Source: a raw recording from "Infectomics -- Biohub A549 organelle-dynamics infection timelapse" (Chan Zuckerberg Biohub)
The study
Live human A549 lung adenocarcinoma cells carrying a fluorescent organelle reporter are imaged in 3D over time on a label-free and light-sheet microscope, uninfected or infected with Zika or dengue virus. With this marker, uninfected and dengue (MOI 5) fields were filmed.

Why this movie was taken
It is one of 12 uninfected control fields (no virus or vehicle added), for comparison with infected wells. Top panel: fluorescence, green = TOMM20 (mitochondria), magenta = mCherry viral infection sensor. From general knowledge, not the record, such sensors are anchored in the endoplasmic reticulum and enter the nucleus once cut by viral protease. Bottom panel: label-free phase of the same field, one plane. Scale 0.168 µm per pixel; 32 frames, 24.9 min apart, from 5 to 17.88 h after the other wells were infected (first-frame time as interpreted from the archive). Frames 5-6, 8, 24 and 27 are empty and shown black. Fluorescence is a projection that may not span the cells' whole depth, with gamma 0.7 and fixed contrast; the brightest parts can saturate. Bleaching, drift and focus are uncorrected. Fields from one well can overlap. The recording was not chosen for any event.

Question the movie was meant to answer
Without virus, how do the mitochondria, sensor signal and cell appearance behave over these hours, and does anything change?

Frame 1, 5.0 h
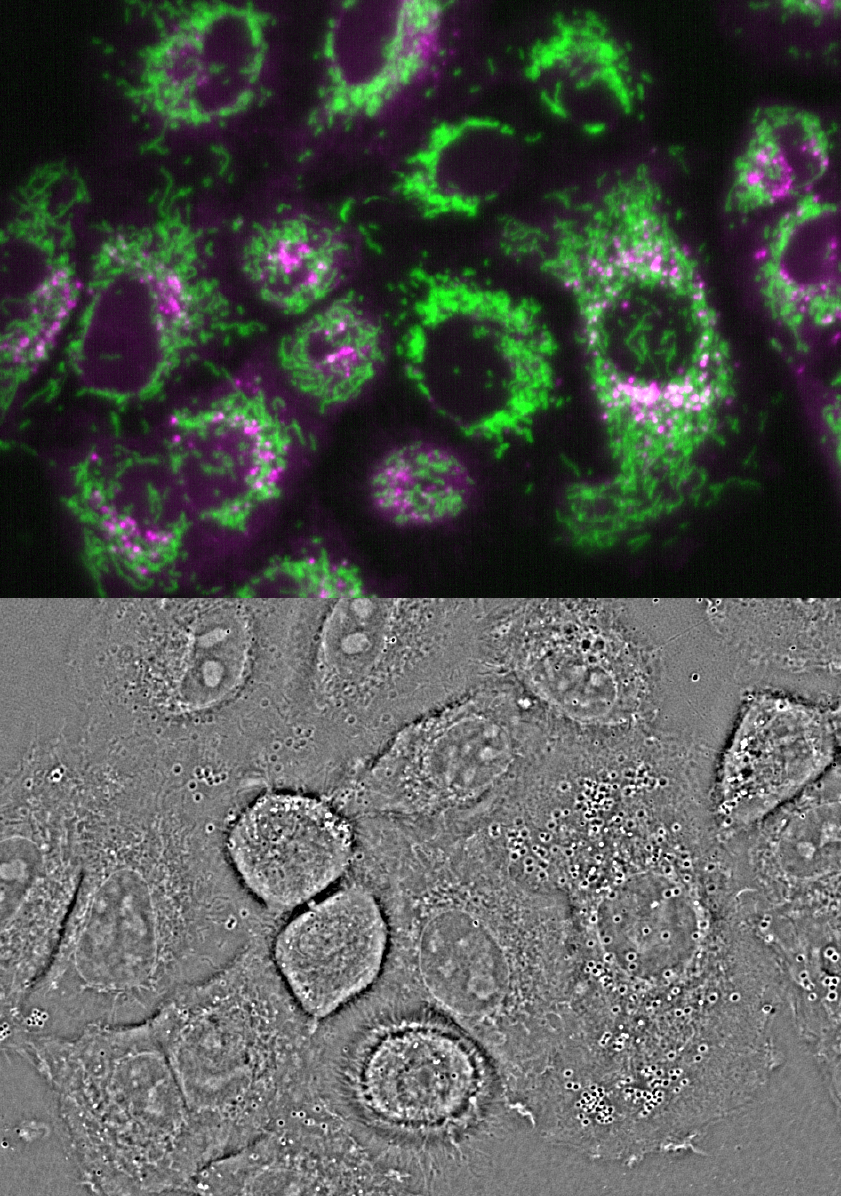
These are A549 lung epithelial cells, a proliferating line that spreads flat and divides about once a day. TOMM20, a receptor of the outer-membrane import machinery, outlines mitochondria, which supply ATP and constantly fuse, divide and travel along microtubules. The sensor should stay out of the nucleus unless viral protease cuts it, so this uninfected field shows how far mitochondria, sensor and cell shape vary without virus.

Most cells look healthy and spread, with intact nuclei, clear nucleoli and mitochondria gathered around the nucleus, thinning outward into separate threads. Cells differ already: the central cell has bright, crowded mitochondria and only weak sensor, with a few faint puncta, while its large neighbour has a fine filamentous network and many refractile vesicles, probably lipid droplets or endolysosomes. The sensor is brightest in juxtanuclear puncta, over a much fainter cytoplasmic haze and faint rims around some nuclei that fit an ER pool. Red fluorescent proteins resist lysosomal proteolysis (PMC9385206), so the puncta may be lysosomal deposits. Faint signal over some nuclei could be ER above and below them, or leak, so it sets the background level.

The cell cycle is active too. One rounded cell, ringed by retraction fibres, has short mitochondria scattered throughout its body and is probably in mitosis. Two compact cells pressed together above it, similar in size, are probably recent daughters, though a single frame cannot prove it.

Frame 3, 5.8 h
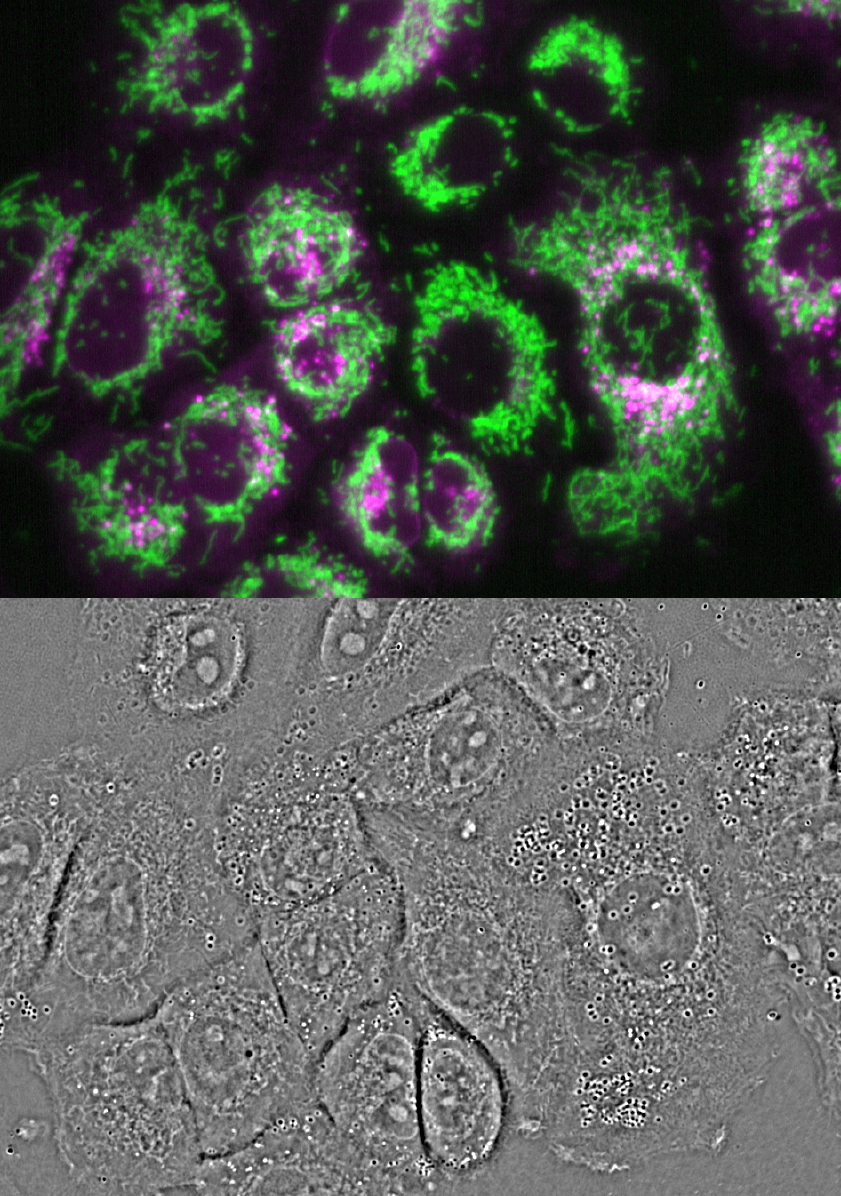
The rounded cell finished mitosis, confirming the earlier suspicion: by 5.4 h two daughters lie side by side, so chromosome separation and cleavage fell within one 25-minute interval. By 5.8 h they have clear nuclei and nucleoli and are spreading, one faster than the other. Both inherited mitochondria in similar amounts, but the faster-spreading one holds about 1.5 times more sensor. The mitochondria, short and scattered in the mother, now line the nuclei, partly as longer threads; in other cells, CDK1 drives Drp1 fission in mitosis (PMC7998912), so its fall would relieve fission and let microtubules reposition organelles. Sensor puncta cluster beside each daughter's nucleus, as lysosomes would near a re-formed centrosome, and a faint sensor rim outlines the nucleus of the richer one, consistent with ER-linked nuclear envelope.

The compact pair above flattened mostly by 5.4 h, then revealed nuclei and nucleoli, strengthening their reading as recent daughters re-adhering after division. A compact cell at the edge also spread.

Interphase neighbours only remodel their networks, and no nucleus gains strong sensor. Faint nuclear signal in new daughters therefore belongs to the uninfected baseline, possibly sensor trapped as envelopes re-formed.

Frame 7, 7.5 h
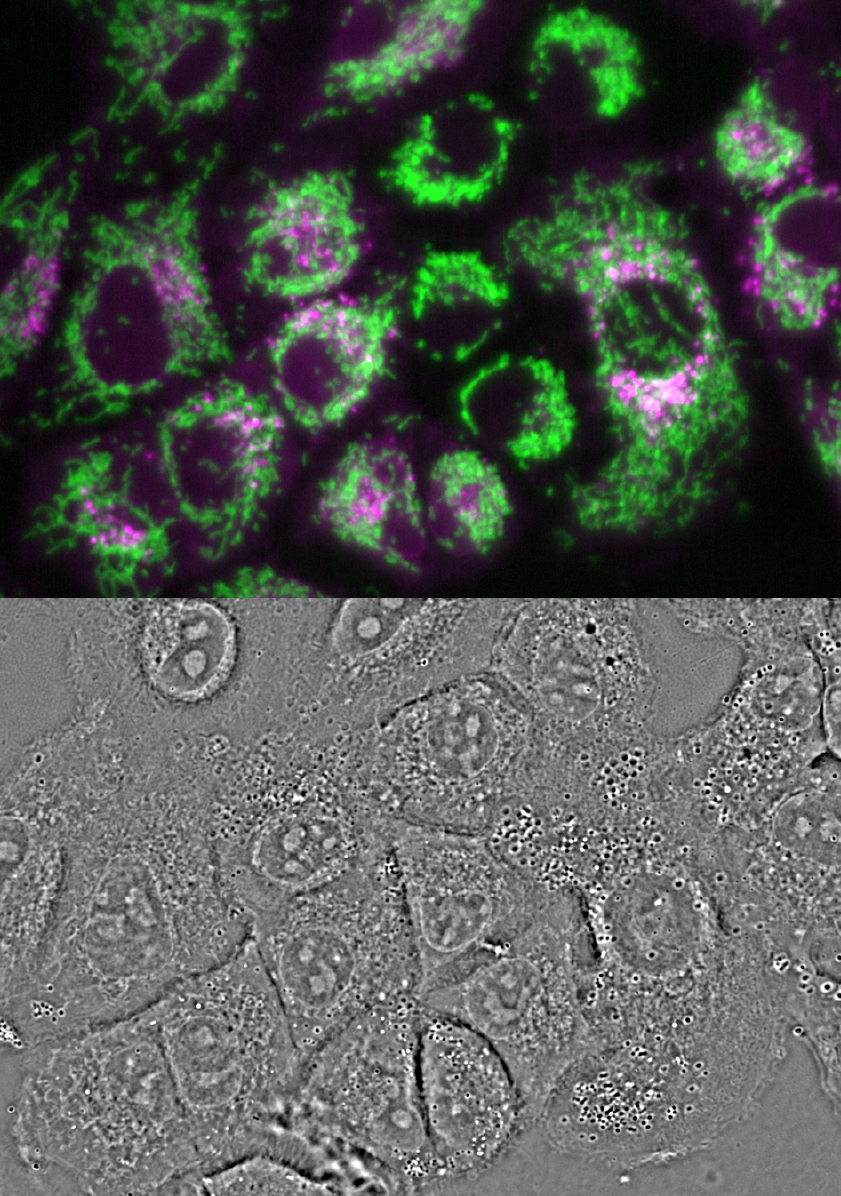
The central cell, flat at 5.8 h, has gone through mitosis and come out as two spreading daughters. By 6.2 h it had rounded up, tethered by retraction fibres, and its crowded perinuclear mitochondria had loosened into loops and short pieces around a mitochondria-free pocket, probably the spindle and chromosomes; one thread about 5 µm long remained, so fragmentation was incomplete. TOMM20 looks dimmer there but recovers in the daughters, so the taller cell probably exceeded the imaged depth. By 7.5 h both daughters have nuclei with nucleoli; the skipped frames hid chromosome separation and cleavage.

Both daughters inherited mitochondria, now mostly capping the nuclear sides facing away from the sister, probably because microtubules gather them toward centrosomes left at the former spindle poles. One also has a thin thread along its nucleus. Both keep their mother's weak sensor, so that trait is inherited.

Their nuclei are dark, whereas some long-flat interphase nuclei carry faint sensor. Cells with so little sensor cannot test my idea of trapping at envelope re-formation. The earlier sister pair remains intact, and no nucleus gains strong sensor.

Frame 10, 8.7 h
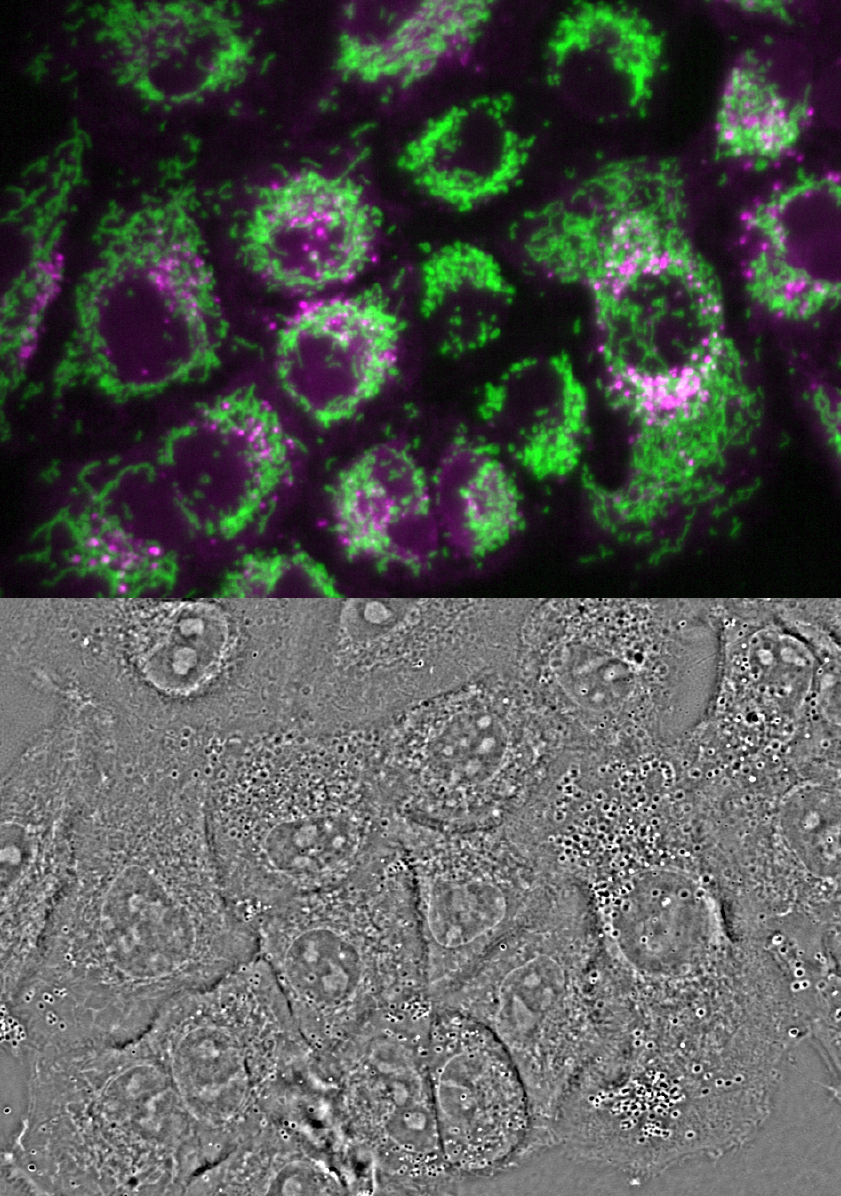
The field stays in interphase: no cell rounds up, and both pairs of sisters keep separate nuclei as they settle. The newest daughters are loosening their mitochondrial caps. The thin thread along one nucleus has become short pieces by 8.3 h, and by 8.7 h fragments lie over or under its sister's nucleus. Fission would explain this, but so would motor transport along interphase microtubules, and 25-minute sampling cannot separate them. Both daughters keep only weak sensor.

The large cell reshapes its network without fragmenting: long threads crossing its nucleus give way to a branched mesh, while its sensor puncta stay beside the nucleus. Its refractile vesicles keep two clusters, one on each side of the nucleus, with little change in packing. Because the far cluster, near the free edge, holds few sensor puncta, those vesicles are probably a different compartment, which favours lipid droplets.

Faint nuclear signal persists in several cells and varies in the older sisters, without a sustained rise. That variation belongs to the uninfected baseline.

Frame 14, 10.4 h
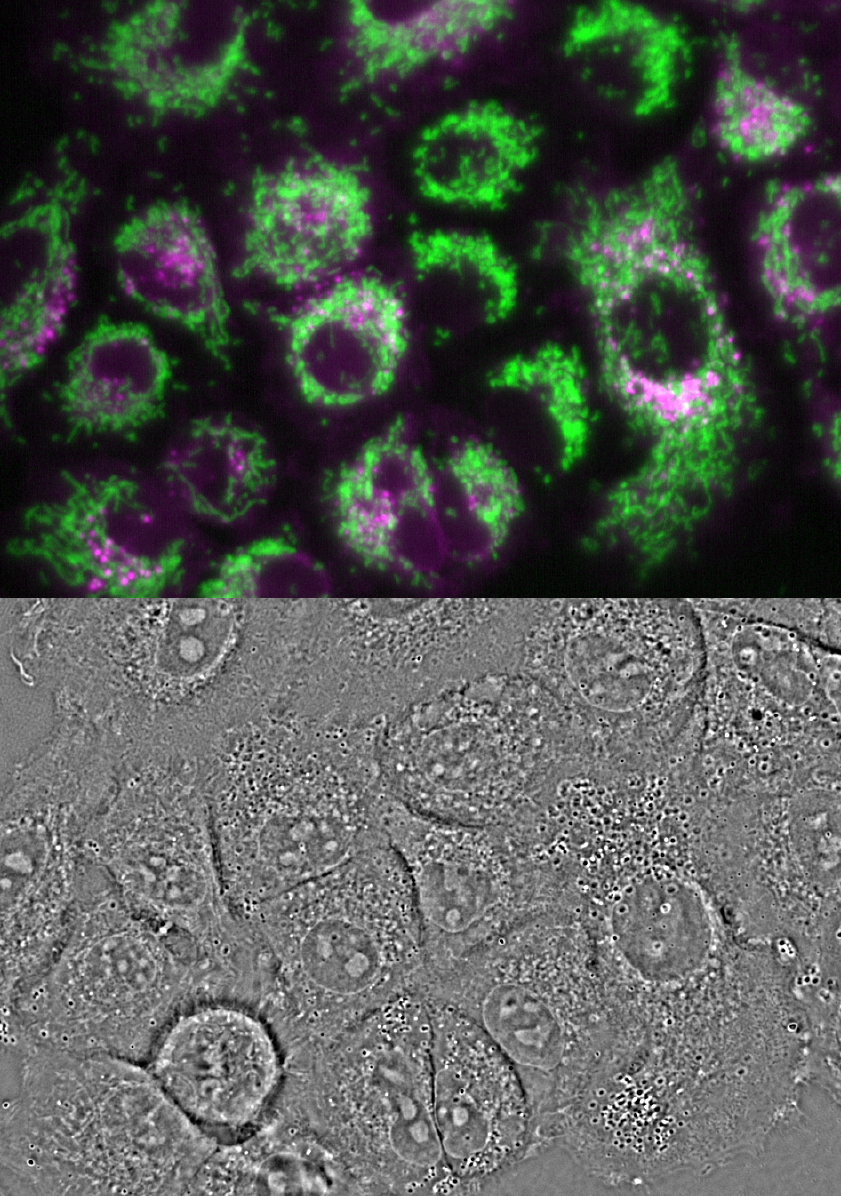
The large cell left of the older sisters divides, and its lower neighbour then enters mitosis, so uninfected cells keep cycling. The first cell, still flat at 9.2 h but with its nucleus rounded and its nucleoli blurred as in prophase, is round by 9.6 h with retraction fibres and short, scattered mitochondria. By 10.0 h it has become two angular daughters, and by 10.4 h both show nucleoli and rebuild perinuclear networks, one already with long threads. Its sensor puncta had gathered on one side, and the upper daughter now holds nearly twice the sensor although TOMM20 is shared about equally, probably because clustered organelles follow their position at cleavage.

The neighbour rounds between 10.0 and 10.4 h. A central band could be aligning chromosomes, yet its dimmer mitochondria remain partly thread-like, so mitotic fragmentation is incomplete or variable here.

The sensor-poor daughters have tightened their mitochondria into crescents, so the loosening seen earlier was temporary and the caps are dynamic. Faint sensor over one new daughter's nucleus matches its mother's level, so trapping remains unresolved; no nucleus gains strong sensor.

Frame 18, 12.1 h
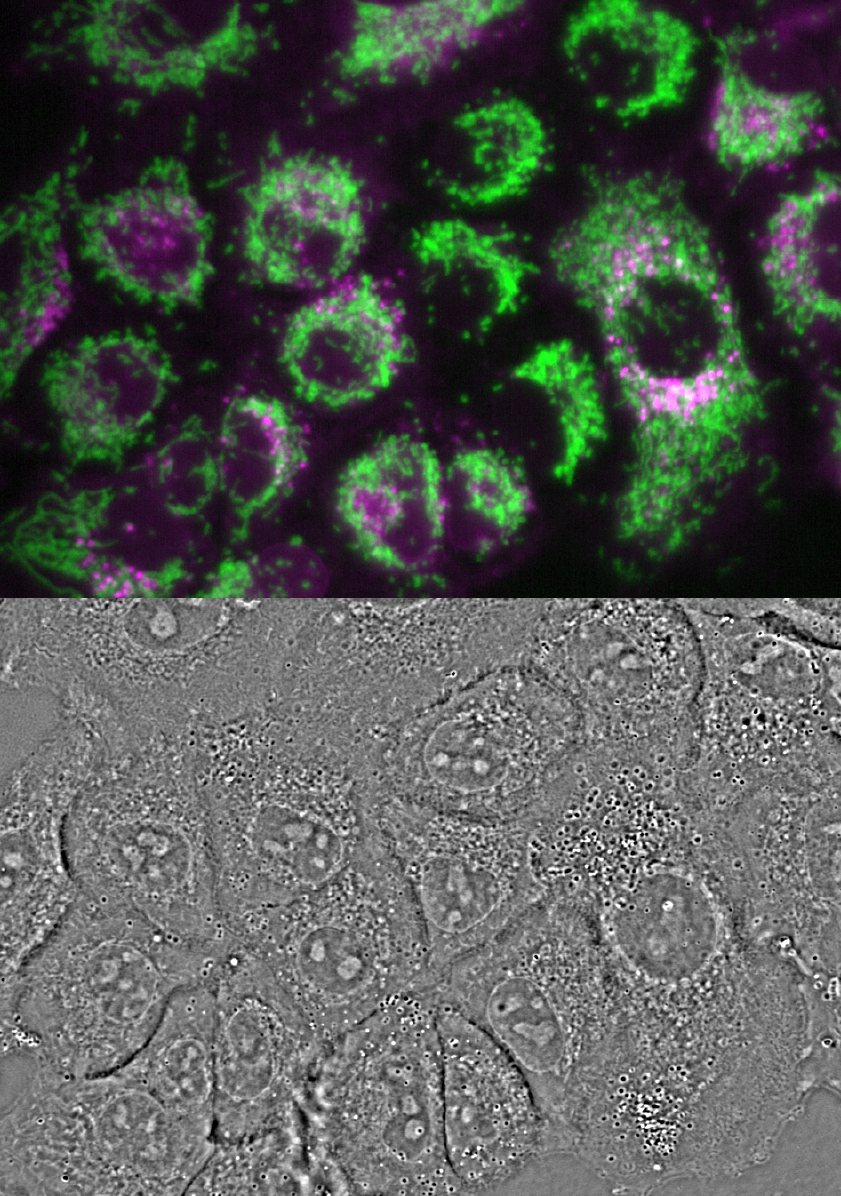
The lower neighbour completes mitosis, so the central band at 10.4 h was probably a metaphase plate. It splits by 10.8 h into two compact but unequal daughters, one covering roughly twice its sister's area in the imaged plane (about 230 against 120 µm²). They flatten substantially by 11.2 h, when a new nucleus is already visible, and by 12.1 h both daughters show clear nuclei and nucleoli, the smaller daughter having the smaller nucleus. Cleavage again fits within one 25-minute interval, while re-spreading takes longer.

Inheritance is again unequal, but here of everything: the larger daughter holds three to four times more sensor and also three to four times more TOMM20. Most sensor puncta were on its side of the mother, yet the matching excess of mitochondria suggests that it simply received more cytoplasm, or that its sister lies partly outside the imaged depth. The sister has only a thin mitochondrial ring. In the richer daughter, puncta partly face the sister at 10.8 h but by 12.1 h lie mainly on the nucleus's far side, where mitochondria also thicken, probably through dynein-driven transport toward the centrosome.

The pair from the preceding division spreads further, and the sensor-poor daughters keep their crescents, so these can persist for hours. No nucleus gains strong sensor, even after this division.

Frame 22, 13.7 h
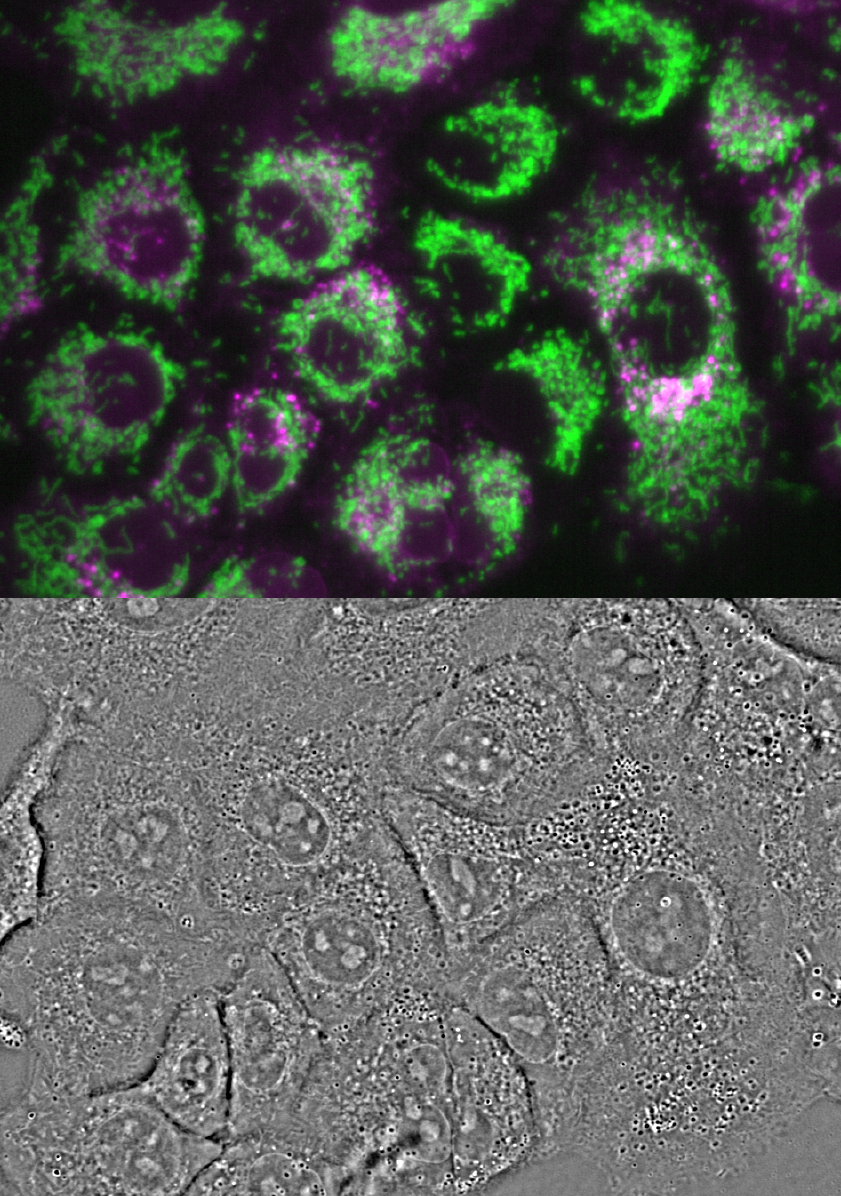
The field stays in interphase: no cell rounds up, and the newest sisters keep separate nuclei. The sensor-rich sister moves its puncta from the nucleus's far side to a cluster at and over its upper end by 13.7 h. Centrosome-directed gathering therefore sets no fixed far-side position, unless centrosome or nucleus moved. Its sister's thin mitochondrial ring persists.

The upper sensor-poor daughter nearly closes its crescent into a ring at 13.3 h, then reopens it, while its sister stays crescent-shaped, so caps fluctuate without a trend.

The large cell scatters its far vesicle cluster outward after 12.9 h while its sensor cluster stays beside the nucleus. This again separates the two compartments, and dispersal suggests motor-driven transport, probably of lipid droplets. At the left edge, a cell draws back into a narrow, thick-margined strip, taking most of its mitochondria and sensor out of view, probably by migrating or retracting.

In the left cell of the lower-central pair, mitochondria now lie between two faintly sensor-rimmed nuclear profiles. The cell stayed flat, and its nucleus had one continuous elongated outline at 5.8 h, so this is probably a lobed nucleus folded around mitochondria rather than division. No nucleus gains strong sensor.

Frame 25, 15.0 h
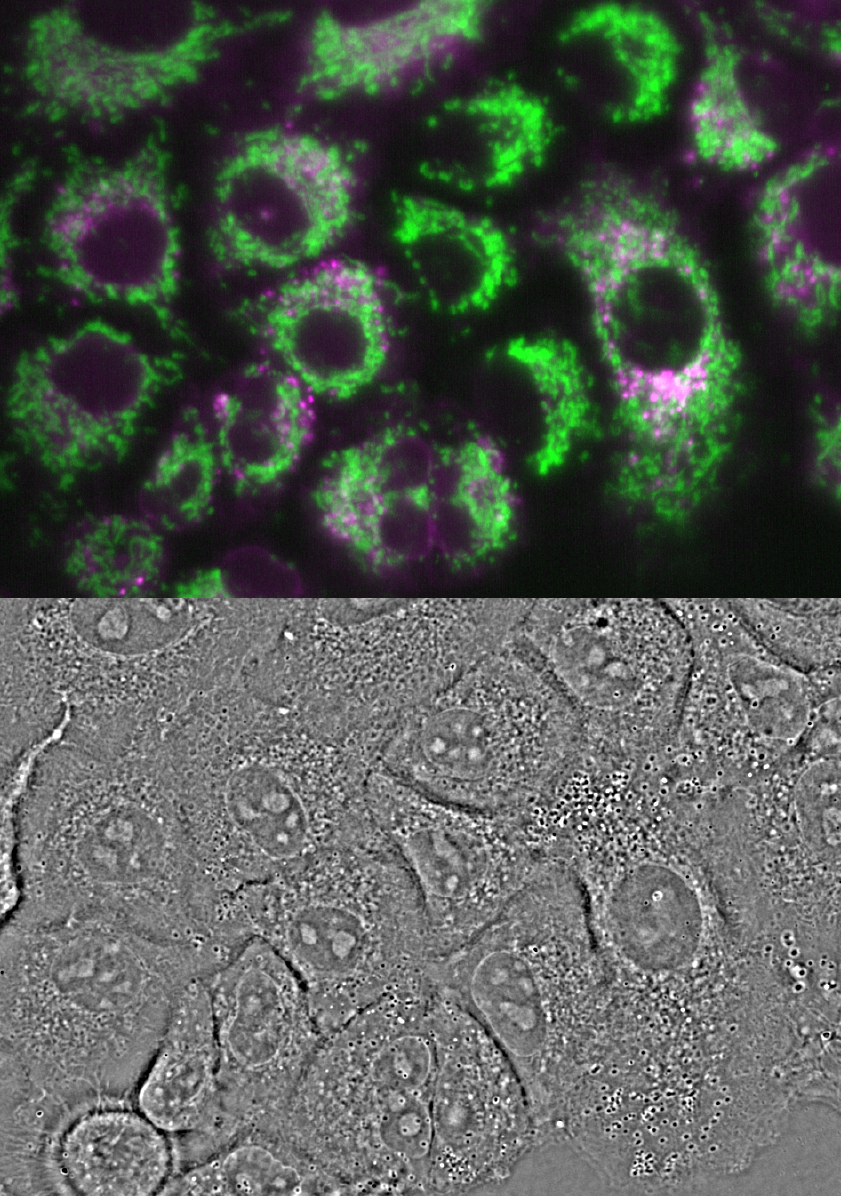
The cell at the lower-left edge enters mitosis, so uninfected cells are still cycling ten hours into the movie. It is flat with a nucleus and nucleoli at 14.1 h and round by 15.0 h, fringed by retraction fibres. Its mitochondria, long threads at 13.7 h, now spread through the body as short pieces mixed with curved threads several micrometres long, so fragmentation is again only partial. Its sensor puncta lie toward one edge, so its daughters may again inherit unequally.

The flat cell of the lower-central pair now shows two adjoining rounded nuclear profiles, each with its own nucleolus, with only a small wedge of mitochondria between them. The cell has not rounded since its nucleus re-formed as a single outline at 5.8 h, so a deeply lobed nucleus is likelier than binucleation.

The sensor-rich sister has dispersed its upper cluster around the nucleus, so its puncta remain mobile. Mitochondria over several nuclei fade together, which suggests a shift in imaged depth rather than coordinated transport. No nucleus gains strong sensor.

